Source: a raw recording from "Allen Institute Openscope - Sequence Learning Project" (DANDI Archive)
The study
Head-fixed mice on a running wheel passively watch three 2 s natural movie clips (A, B, C) while four visual cortical areas are imaged at two depths each. Random-order sessions come before and after training on the fixed order A-B-C. The project asks whether cortical neurons come to predict a learned sequence, and whether this is common to several areas.

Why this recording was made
It is one of many, not chosen for what it shows; random-order session, 3 earlier training sessions, 31 min in. Awake female mouse 688426, 153 days, Cux2-CreERT2;Camk2a-tTA;Ai93(TITL-GCaMP6f). Two-photon imaging of V1, 273 µm deep; GCaMP6f in upper-layer excitatory neurons brightens when a cell fires. Left: fluorescence, fixed contrast. Right: same field, dF/F against each pixel's median in this clip, 0 (black) to +54% (white); flickering speckle is noise. 142 frames over 59.32 s (about 0.42 s each, 4 raw frames averaged); 1.2 µm pixels. Motion-corrected by the authors, cropped, shrunk and smoothed; single depth; orientation may be rotated or mirrored. Stimuli change every 2 s (0.8, 2.8 s and so on); grey at 28.8, 40.8 and 48.8 s, clips otherwise. Running (3 s means): 9 cm/s at 0-3 s, about 0 at 3-12 s, 22 at 12-15 s, then 42-60 except 15 at 39-42 s.

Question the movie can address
Which cells change brightness, when, and is there any relation to the clips, grey screen or running?

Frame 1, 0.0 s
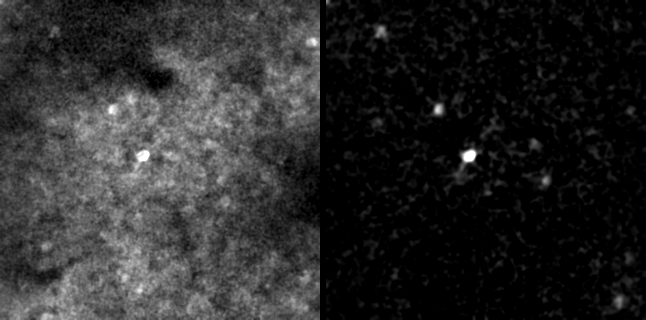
These are upper-layer excitatory neurons of mouse V1, probably in deep layer 2/3 or near the layer 4 border at this depth. They receive visual input from the thalamus, directly or through layer 4, mixed with local recurrent, feedback and arousal-related input. Each spike opens voltage-gated calcium channels, and GCaMP6f binds the incoming calcium and brightens, then fades over several hundred milliseconds, so brightness is a smeared report of recent firing. The hazy background is mostly neuropil, the unresolved dendrites and axons between somata, and the dark patches are probably blood vessels or their shadows. The random clip order lets us ask whether a cell follows a particular clip, the grey screen or running, though one minute offers few repeats.

A clip is on screen and the mouse is running slowly, yet firing is sparse. One central neuron is strongly active, saturating the dF/F scale, with fainter signal trailing from its soma, probably calcium in its own dendrite. A second neuron nearby is clearly raised, and a handful of others are weakly so, while most of the field sits near baseline. Such sparseness is typical of upper-layer V1 in other work. One frame cannot say whether the clip, locomotion or spontaneous activity drives these cells.

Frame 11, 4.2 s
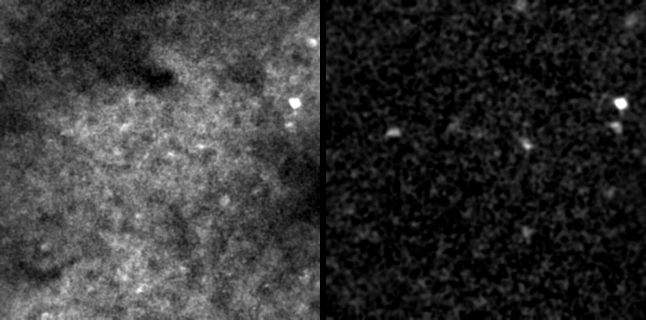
Activity passes from one small group of neurons to another instead of persisting in a fixed set. The central cell stays saturated to 0.8 s, dims through 1.3-1.7 s and is almost gone by 2.1 s. It probably stopped firing around the clip change at 0.8 s, with GCaMP6f's slow calcium unbinding adding the tail. At 1.7-2.1 s different, scattered cells are lit, and they are quiet or nearly so by 2.9 s. After the 2.8 s change the field is almost silent, then at 4.2 s another cell saturates with a weaker one beside it and a few others elsewhere.

The neuropil also rises by a few percent across the whole field, from 1.7 s (0.9 s into its clip) and again at 4.2 s (1.4 s into the next). That could be shared input driven by clip content, but spontaneous fluctuation could do the same; the resting tissue pattern is unchanged, so a focus drift is unlikely. The mouse has been nearly still since 3 s, so the 4.2 s burst does not need running.

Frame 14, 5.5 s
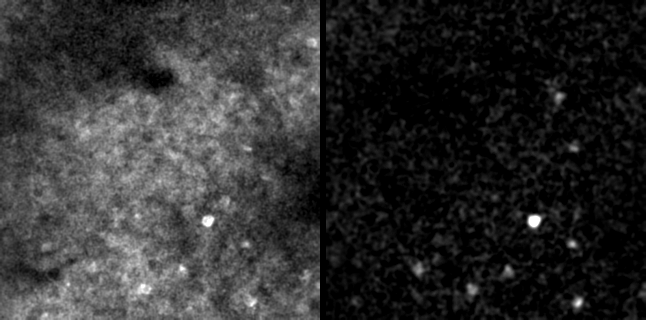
The active set turns over around the 4.8 s clip change. The neuron that saturated at 4.2 s is still saturated at 4.6 s, weak at 5.0 s and at baseline by 5.5 s. That fall fits firing that stopped near the change, followed by GCaMP6f's decay. At 5.0 s several other neurons are faintly lit, and by 5.5 s one of them saturates while a few more have brightened. GCaMP6f rises within tens of milliseconds to a few spikes, so this growth over two frames suggests continued firing, though frame averaging blurs onsets.

The new cells are scattered among silent ones, as expected from the salt-and-pepper tuning known in mouse V1, where nearby cells share tuning only weakly [PMC4974656]. The mouse is nearly still, so a change of visual input is a better candidate than running, but the near silence after the 2.8 s change shows that not every transition recruits many cells. The faint neuropil rise of 4.2 s eases at 4.6 s and returns at 5.0 s, just after the change, so it comes in pulses and is not confined to one clip.

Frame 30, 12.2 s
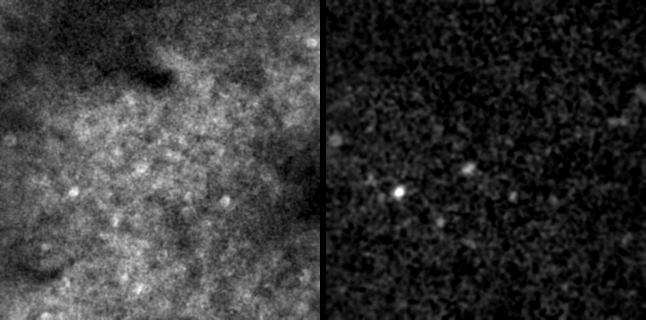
V1 neurons fire in short bursts separated by quiet stretches while the mouse rests. Several neurons lit at 5.5 s, including the saturated one, are still raised but mostly weaker at 6.7 s. Because GCaMP6f fades within several hundred milliseconds, they probably kept firing through this clip. A new volley comes at 7.2 s, 0.4 s after the 6.8 s change, when one neuron saturates and others brighten; most are near baseline by 7.6-8.0 s, so early clip content is a candidate drive. The neuron that saturated at 5.5 s rises again at 8.0-8.4 s and faintly at 10.1 s, so it is not tied to one clip.

Another neuron saturates at 9.3 s, early in the next clip. At 10.5 s four scattered neurons are strongly lit at once, before the 10.8 s change, so they follow late content of that clip or ongoing activity and not the transition. Two still saturate at 10.9 s, and all are fading or near baseline by 11.8 s, when the neuron of 9.3 s fires again. By 12.2 s yet another neuron saturates.

Diffuse background is higher at 8.8 and 12.2 s but low at 10.1 s, 1.3 s into its clip, weakening the earlier hint of fixed timing. Running resumes around 12 s, so arousal could contribute at 12.2 s; the 8.8 s rise came while the mouse was still.

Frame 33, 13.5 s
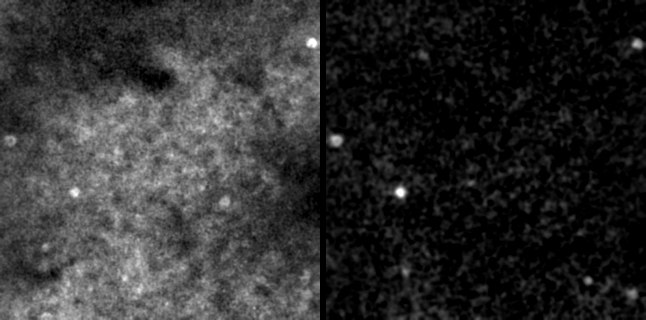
One neuron keeps firing across the 12.8 s switch, which restarts the same clip, while the cells around it turn over. The neuron that saturated at 12.2 s stays saturated through 13.5 s, longer than GCaMP6f's decay would normally allow without new spikes, although saturation hides changes in its rate. During the opening second of this clip's previous run it was silent, so that content alone does not drive it; running, stimulus history or ongoing local activity are better candidates.

Two other neurons flash at 13.0 s, one of them saturating, and both are much weaker by 13.5 s. This fits a brief volley near the restart, perhaps an onset response, but the saturating one also fired at 10.5 s, before the clip's first run began, so the onset cannot be its only trigger. By 13.5 s a ring-shaped soma, faintly raised since 12.2 s, has brightened, as has another cell at the opposite edge. The ring is expected because GCaMP6f is largely excluded from the nucleus.

The diffuse background is lower at 13.5 s than at 12.2 s despite running, so locomotion is not producing a sustained field-wide rise here.

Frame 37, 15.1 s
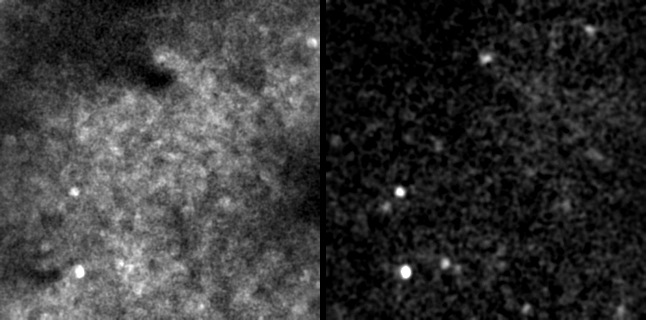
A new volley begins around 14.8 s, when the same clip restarts, while the persistent neuron keeps firing into this third run. That neuron saturates through 14.3 s, then looks slightly weaker at 14.7 and 15.1 s. More than 2 s of sustained signal needs repeated spiking, and it spans every part of the clip, so no single clip feature can be its sole cause; running or ongoing drive remain candidates. The ring-shaped neuron, by contrast, peaks at 13.9 s and is near baseline by 15.1 s, starting its fall before the restart.

At 14.7 s three other neurons are bright. Two fade sharply by 15.1 s, fitting brief bursts, while the third, faintly active earlier in the clip, becomes the brightest cell. Beside one of the fading neurons, a neighbour roughly 15 µm away lights up, showing how finely firing is divided. Since the 14.7 s frame may straddle the restart, late-clip and onset responses cannot be separated. Neuropil rises by about 5% at 15.1 s as running speeds up, but similar rises occurred at rest.

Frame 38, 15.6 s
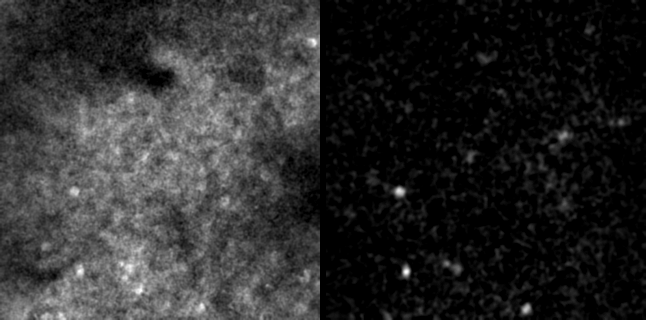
The volley that began around 14.8 s is already dying away within its clip, and only a few neurons are still firing. The brightest cell at 15.1 s has shrunk to a smaller, weaker spot by 15.6 s, a drop that fits a short burst followed by GCaMP6f's decay. The two neurons that were fading at 15.1 s are now near baseline or faint. Beside one of them, the close neighbour that outshone it at 15.1 s has dimmed too, and the pair now glow about equally, so the neighbour's burst came later and was just as brief.

The persistent neuron is dimmer but still clearly raised, so its drive is probably weakening without having stopped. One cell near the edge brightens and a few others become faintly raised, 0.8 s into the clip, which suits later clip content or ongoing activity better than an onset response.

The neuropil falls back across the field although running is now fast. That weakens locomotion as the cause of the 15.1 s rise.

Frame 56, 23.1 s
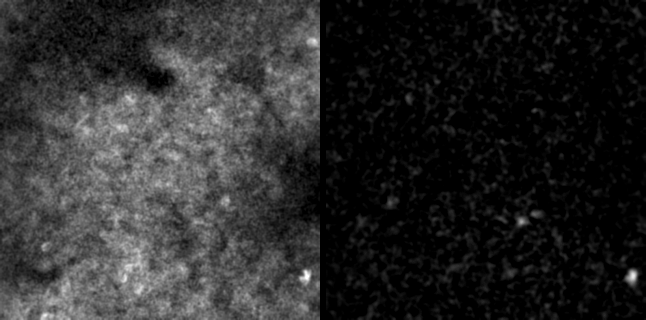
V1 neurons keep trading activity during fast running, and the field nearly falls silent at 19.4-19.8 s, so locomotion alone does not sustain their firing. The neurons bright at 15.6 s, including the persistent one, are at or near baseline by 16.8 s, further weakening running as its sole drive.

At 16.4 s one neuron flares late in its clip and is already fading at 16.8 s, when two others saturate near a clip change. One of those was rising at 16.4 s and the other, a central cell, was faintly raised at 15.6-16.0 s, so the switch did not start their activity. The central one is weak by 18.1 s, clearly raised again at 18.5-18.9 s and faint to 20.6 s, while the other decays over about 2 s, probably with some further spiking.

The neuron that flared at 16.4 s fires again at 20.2-20.6 s, dims around the 20.8 s restart of the same clip, and bursts once more at 21.9 s. Its bursts fall late in the first run but mid-way through the second, so they do not mark one moment of the clip. It is near baseline by 23.1 s, just after the 22.8 s change, while an edge neuron that saturated from 21.9 s remains bright and two others glow weakly. This uneven turnover suits separate drives better than one shared switch.

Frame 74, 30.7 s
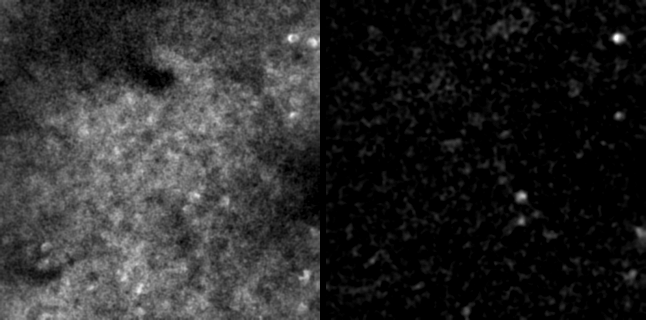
V1 keeps firing in small, changing groups after the clips give way to grey, so these neurons do not need movie content to be active. The edge neuron that was bright at 23.1 s is weak by 24.0 s, when a different cell saturates. That cell stays strong across the 24.8 s change to 25.7 s, fires again at 27.8 s and once more in grey at 29.9-30.3 s, so it follows no single stimulus. A short volley joins it at 25.2 s, 0.4 s after the change, another cell flares at 25.7 s, more at 26.5 s, and a separate cluster glows at 26.9 s. At 28.2-28.6 s, with a clip still playing and the mouse running fast, the field is almost silent.

At 29.4 s, 0.6 s into grey, a central neuron brightens along with a thin process, probably its own dendrite. It had also risen at 22.3 s, before the 22.8 s change, so its timing does not point to transitions. It is still lit at 30.3 s, when about eight neurons are active together, one saturating and another a neighbour about 25 µm away; most have weakened by 30.7 s. This volley, the largest of the interval, comes 1.5 s into grey and ahead of the next clip, so running-related, recurrent or spontaneous drive is more plausible than a visual transition.

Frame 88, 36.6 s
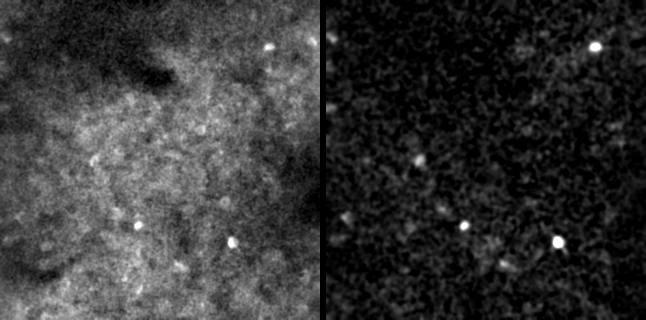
Firing in V1 nearly dies out partway through this stretch of clips, then returns in a new set of neurons, although the mouse runs fast throughout. The cells lit at 30.7 s have faded by 31.6 s, 0.8 s after grey gave way to a clip, when another neuron saturates along with a short process, probably its dendrite. By 32.8 s it is near baseline and a different cell beside a dark vessel flashes, followed at 33.2 s by a third. The clip that starts at 32.8 s is the same one again, yet it lights different cells, so they do not simply report its content. By 33.7 s and through 34.5 s almost no soma stands out, so fast running alone does not recruit these cells.

The clip that starts at 34.8 s brings activity back. At 35.3 s, 0.5 s in, two neurons are strongly lit and a third at the edge brightens, all candidates for early-clip responses, and they weaken by 35.8-36.2 s. Another neuron saturates at 35.8-36.6 s, probably through continued spiking, and two distant neurons join it by 36.6 s, too late for onset responses. The neuropil also rises across the field by about 5%, consistent with broader shared input. The contrast between successive clips fits selective visual drive, though spontaneous fluctuation could produce it too.

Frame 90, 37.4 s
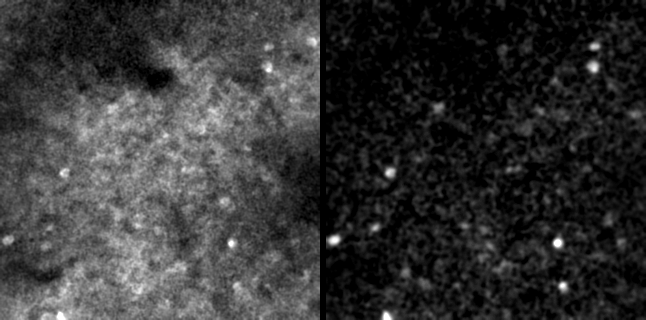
V1 swaps much of its active set as the same clip restarts at 36.8 s, this time by recruiting cells and not by falling silent. Of the three neurons saturated at 36.6 s, one falls steadily towards baseline by 37.4 s and another is clearly weaker, as expected if they stopped or slowed firing and GCaMP6f is decaying. The third stays bright, so it probably kept spiking past the restart.

New cells join in steps. At 37.0 s one neuron flares and two others begin to rise, one of them about 25 µm from the fading cell. By 37.4 s the flare is nearly gone, as a brief burst followed by GCaMP6f's decay would be. The two rising cells are brighter, and a further neuron and two at the field's edges have lit up.

This staggered recruitment, within 0.6 s of the restart, looks like early-clip responses, but the clip's first run, 2 s before, began from near silence and with mostly other cells. Its opening content therefore does not fix which neurons fire. One edge cell is a possible exception, since it brightens about 0.5-0.6 s into both runs.

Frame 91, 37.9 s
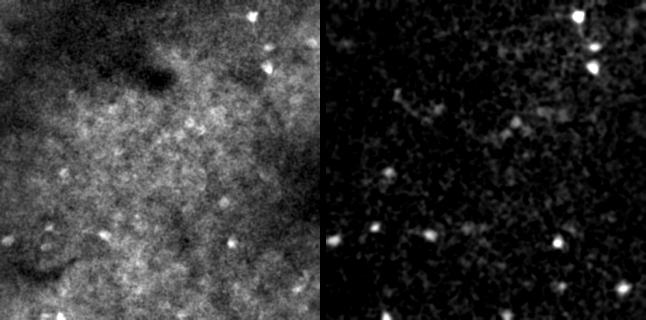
V1 keeps adding neurons to the active set 1.1 s into this clip, making it the most crowded moment so far, with about thirteen cells clearly raised. Three cells that were near baseline at 37.4 s are now bright, one saturating with a thin process leaving its soma, probably its own dendrite. V1 visual latencies are typically around a tenth of a second or less, and GCaMP6f rises quickly, so these cells are too late for a simple onset response. Far fewer cells were lit at the same point of this clip's first run, so later clip content alone does not explain the crowd; recurrent input or spontaneous firing fits better.

Some earlier recruits strengthen, including the close pair about 25 µm apart, and the neuron that fired across the restart stays saturated, probably still spiking. Two others dim, as expected when firing slows and calcium unbinds from GCaMP6f. A small group of neighbours near the centre also glows faintly.

The diffuse background falls slightly in places while somata brighten, so a field-wide brightness change cannot explain the recruitment.

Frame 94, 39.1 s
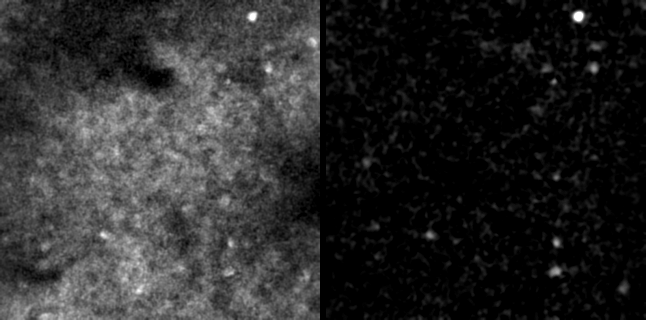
V1 loses most of its crowded active set in stages, with the largest drop around the 38.8 s clip change. The faintly lit central group falls away by 38.3 s, and two edge cells fade by 38.7 s, before the switch has had much time to act. Late clip content or ongoing activity explains these losses better than the transition. The close pair about 25 µm apart holds bright through 38.7 s, then drops by half or more by 39.1 s along with another previously bright cell. That shared, steep fall fits spiking that stopped near the change, followed by GCaMP6f's decay.

One neuron remains saturated across the switch, probably with further spikes, although its fine process is no longer visible. Another, previously near baseline, lights up at 39.1 s, about 0.3 s into the new clip, making it a candidate onset responder. Running averages much slower from 39 s, so reduced locomotor drive could also contribute to the late drop.

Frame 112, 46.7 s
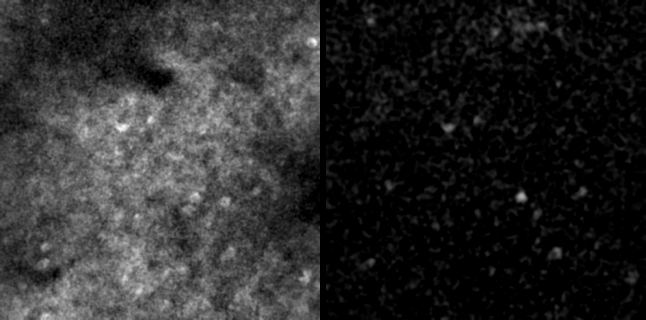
V1 neurons stay active through the second grey screen, supporting the earlier evidence that these cells can fire without movie content. The neuron that saturated at 39.1 s fades by 40.4 s, when a cell beside a dark vessel is already bright. That cell saturates at 41.2-41.7 s, 0.4-0.9 s into grey, so its activity began during the preceding clip. Three other neurons are raised at 41.7 s, two of them saturating by 42.1 s, and the neuropil also rises although running is slower, which argues against fast locomotion as a requirement.

Just after the clip returns, at 42.9 s, the vessel-side cell is quiet. One of the neurons active in grey dims to 43.3 s and then bursts again at 43.8-44.2 s, midway through the clip. A neighbour about 45 µm away saturates at 44.6 s while this cell is already falling, so the decline starts before the 44.8 s change and the pair is not locked together. The neighbour fires once more at 45.9 s.

Another neuron with a short process, probably a dendrite, brightens at 45.4-45.9 s and fades by 46.7 s. Two more flash at 46.3 s and a central cell is raised at 46.7 s, so turnover continues under resumed fast running.

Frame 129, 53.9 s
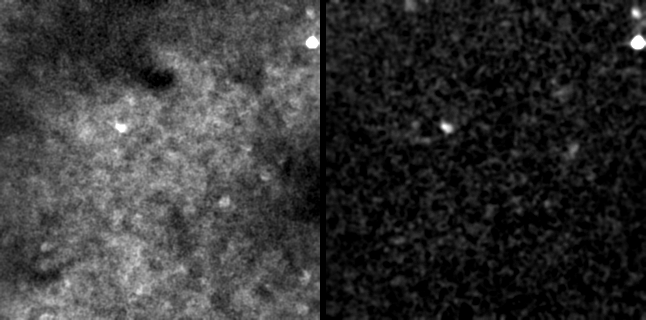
V1 stays sparsely active through the third grey screen, then falls almost silent during the next clip before a few neurons fire strongly. The central cell of 46.7 s is at baseline by 47.1 s. By 48.0 s different neurons glow, one of them an edge cell that stays moderately raised across the start of grey. At 49.2 s, 0.4 s into grey, two well-separated cells are bright and already weak by 49.6 s. They are candidates for a response to the clip's end, but neither fired at the two earlier grey onsets. By 50.5 s the edge cell has flared, with a central partner about 250 µm away and a third cell lit since 49.6 s. Firing in grey cannot be tied to current movie content, so running, recurrent or spontaneous drive is plausible.

The edge cell and its partner weaken together by 51.3 s and are at baseline by 52.6 s. In the next clip the edge cell saturates first, at 53.4 s, and the partner follows at 53.9 s, 1.1 s in. Firing near each other in grey and in a clip hints at shared input not specific to content, but the offset onsets and only two coincidences leave chance open. A neighbour of the edge cell also fires at 53.9 s, and the neuropil rises by a few percent. Fast running spans both the silence and this burst, so its presence alone explains neither.

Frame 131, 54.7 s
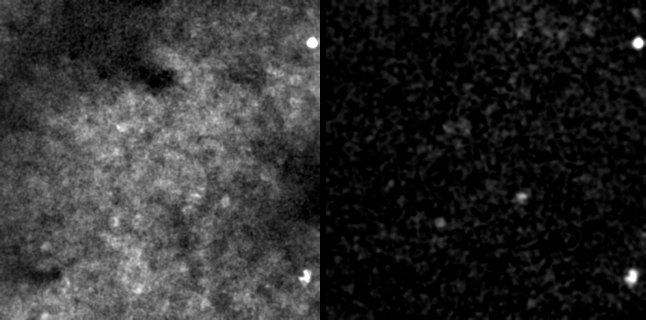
The pair of distant neurons that fired together at 53.9 s comes apart within this clip, weakening the idea that one shared input drives both. The edge cell stays saturated through 54.7 s, probably still spiking, while its far partner dims at 54.3 s and is near baseline by 54.7 s, as expected when firing stops and calcium unbinds from GCaMP6f. The edge cell's close neighbour has already faded by 54.3 s, so proximity does not keep these cells together either.

Other neurons take their place. One brightens with a short process, probably its dendrite, at 54.3 s and is weaker a frame later, fitting a brief burst. A central neuron, faint at 54.3 s, strengthens by 54.7 s, so its activity precedes the 54.8 s change. Another cell near the edge jumps from near baseline to saturation at 54.7 s. Its steep rise suggests a strong burst, but because this frame may touch the change, late-clip and onset responses cannot be separated.

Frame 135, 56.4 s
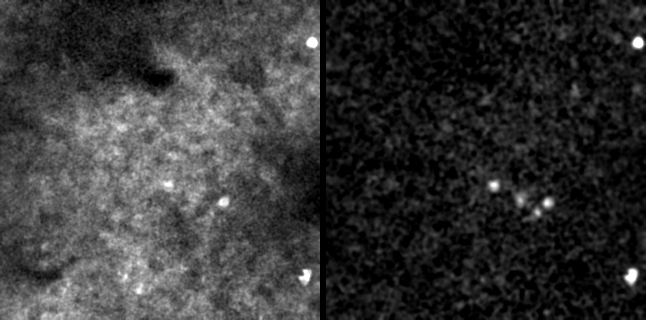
V1 follows the 54.8 s clip change with brief, successive bursts, then recruits a compact central group late in the clip. At 55.1 s, 0.3 s after the switch, a central neuron saturates while fine processes appear nearby, perhaps its dendrites. It fades by 55.5 s and is near baseline by 56.0 s, so it is a candidate onset responder. Two other neurons that glow at 55.5 s are just as transient. At 56.0 s another central cell saturates and by 56.4 s three neighbours within about 70 µm of it have joined, one apparently the central neuron that was active at 54.7 s. Their timing suits late clip content or local recurrent input better than onset.

The two edge neurons saturated at 54.7 s both dim and recover, but out of step. The lower one drops almost at once, at 55.1 s, and is climbing again by 55.5 s, while the upper one declines more gently to 55.5 s; both are strong by 56.0 s. Such staggered dips are better explained by separate pauses in firing than by one shared input or a focus shift. The diffuse background is low at 55.1-55.5 s and rises by 56.4 s as the central group lights up.

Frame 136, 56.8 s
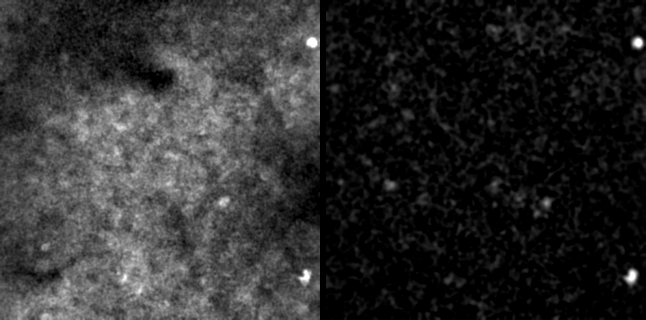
The compact central group in V1 loses its activity almost as quickly as it gained it. All four neurons fall together from bright or saturated at 56.4 s to faint or near baseline, with the cell nearest the right edge of the group keeping the most signal. A drop this steep over one 0.42 s step fits spiking that stopped shortly before or around the 56.8 s clip change, followed by GCaMP6f's decay. The shared fall suggests a common late-clip or local recurrent drive that was withdrawn, though one episode cannot separate these.

The two edge neurons stay saturated, so they probably keep spiking into the switch. The neuropil also dims across the field, but with the edge cells unchanged a focus shift is an unlikely cause of the central loss.

One neuron to the other side of the group becomes faintly raised, and a thin, winding process is just visible above the speckle, perhaps a dendrite or axon. Neither yet amounts to a clear onset response.

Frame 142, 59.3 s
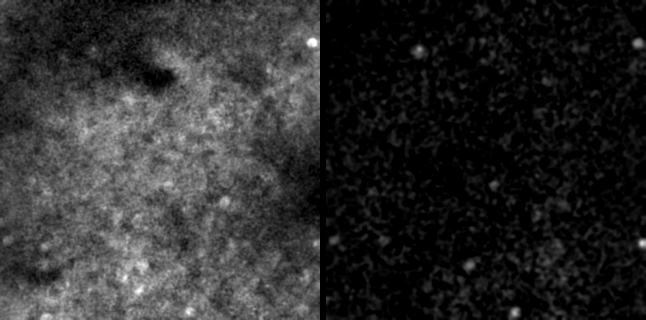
V1 separates the two edge neurons that had been firing together and ends the clip with a sparse, mostly new active set. After the 56.8 s change, the lower one drops from saturation to weak by 57.2 s and is near baseline by 58.1 s, fitting firing that largely stopped near the switch. The upper one stays at or near saturation through 58.1 s, so it probably kept spiking, then dims by 58.5 s. Their divergence weakens the idea that one shared input governs both.

Two members of the compact central group fire again at 57.6 s, 0.8 s into the clip, one of them strongly, while the other two stay weak. The group therefore does not act as a fixed unit, and its firing is not confined to the clip that recruited it. By 58.9 s, about when the next clip begins, another edge neuron jumps to saturation, then weakens. It is a candidate onset responder, although late-clip firing cannot be excluded. Two other neurons become moderately raised around this change, one of them flickering, and are still lit at 59.3 s.

Over this minute, activity turned over during clips, grey and running, and no neuron can be given a reliable preference from so few repeats.

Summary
Upper-layer excitatory neurons in V1 combine thalamocortical, recurrent and state-related input. Their spikes admit calcium, which GCaMP6f reports with a tail of several hundred milliseconds. Throughout this minute the population fires sparsely, in small, changing groups scattered among silent neurons: of about 100 cells that fire clearly at some point, two or three are clearly raised at a typical moment and thirteen at most. One central cell dominates at 0.0 s and is almost gone by 2.1 s. Other cells fire at 4.2-5.5, 7.2 and 10.5 s, while the mouse is nearly still. One neuron stays active from 12.2 to 16.0 s, as running resumes and speeds up. During fast running the field nearly falls silent at 19.4, 28.2-28.6 and 33.7-34.5 s, then becomes most crowded at 37.0-38.3 s and thins by 39.1 s. Neurons also fire in grey, with a volley at 30.3 s and single cells at 41.2-42.1 and 49.2-50.5 s. Two distant cells overlap at 53.9 s, then diverge, and a compact central group peaks at 56.4 s, with two members firing again at 57.6 s. Neuropil brightness drifts by up to about 5% across the whole field.

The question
The movie answers this partly. Different neurons clearly brighten at different times, as at 0.0, 15.1, 36.6, 53.9 and 59.3 s. A relation to the clips is not detectable here. Onsets of activity are spread through the 2 s clips, and the active set changes no more across a clip change than within a clip. Repeats of a clip do not bring back more similar activity than different clips do: the same clip runs at 34.8 and 36.8 s with a near-silent start the first time and a crowd the second. The same comparison does find clip-locked activity in a posteromedial field of another mouse, so a strong, common clip response would probably have shown. One edge cell that brightens 0.5-0.6 s into two consecutive runs of the same clip is only a candidate. In other work V1 responses to natural movies are sparse, well timed but stochastic [PMC8397750], so weak selectivity could be missed in six to ten repeats. Grey and clips have equal numbers of active cells (about 2.5 at a time), so current movie content is not required. Rest and running are equal too (about 2.5), although rest lasts only 9 s; elsewhere, running raises V1 excitatory activity under both gratings and grey [PMC5030095]. Running is thus neither required nor sufficient here. Sequence prediction cannot be judged from one random-order minute.

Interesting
1. Some neighbours fire together briefly: a pair about 25 µm apart holds bright until 38.7 s, and four central cells within about 70 µm peak at 56.4 s and fade by 56.8 s. Cells less than 30 µm apart are on average slightly more correlated (about 0.05 against 0.01), which fits the weak spatial clustering of tuning known in mouse V1 [PMC4974656]. They may share input or local connections. Confidence is low, because the excess is borderline and other neighbours diverge. Compare noise correlations with distance across the session, using neuropil controls, then test connectivity with targeted photostimulation.

2. One neuron stays active from 12.2 to 16.0 s, through three consecutive runs of the same clip, yet it was silent during the opening second of the first. Clip content alone therefore does not explain it; it may integrate over longer times or follow arousal at running onset. Sustained spiking is fairly likely, but the cause is unknown. Align its activity to many running onsets and clip repeats, with pupil size.

3. The upper edge neuron looks bright in raw fluorescence even when its dF/F is low (0.0, 15.1 s), is raised again from 47.5 s and saturates from 53.4 s. It may express more indicator or fire tonically, which a median baseline would hide. The brightness is clear, its cause uncertain. Targeted patch recording and its fluorescence during long quiet periods would help separate these.

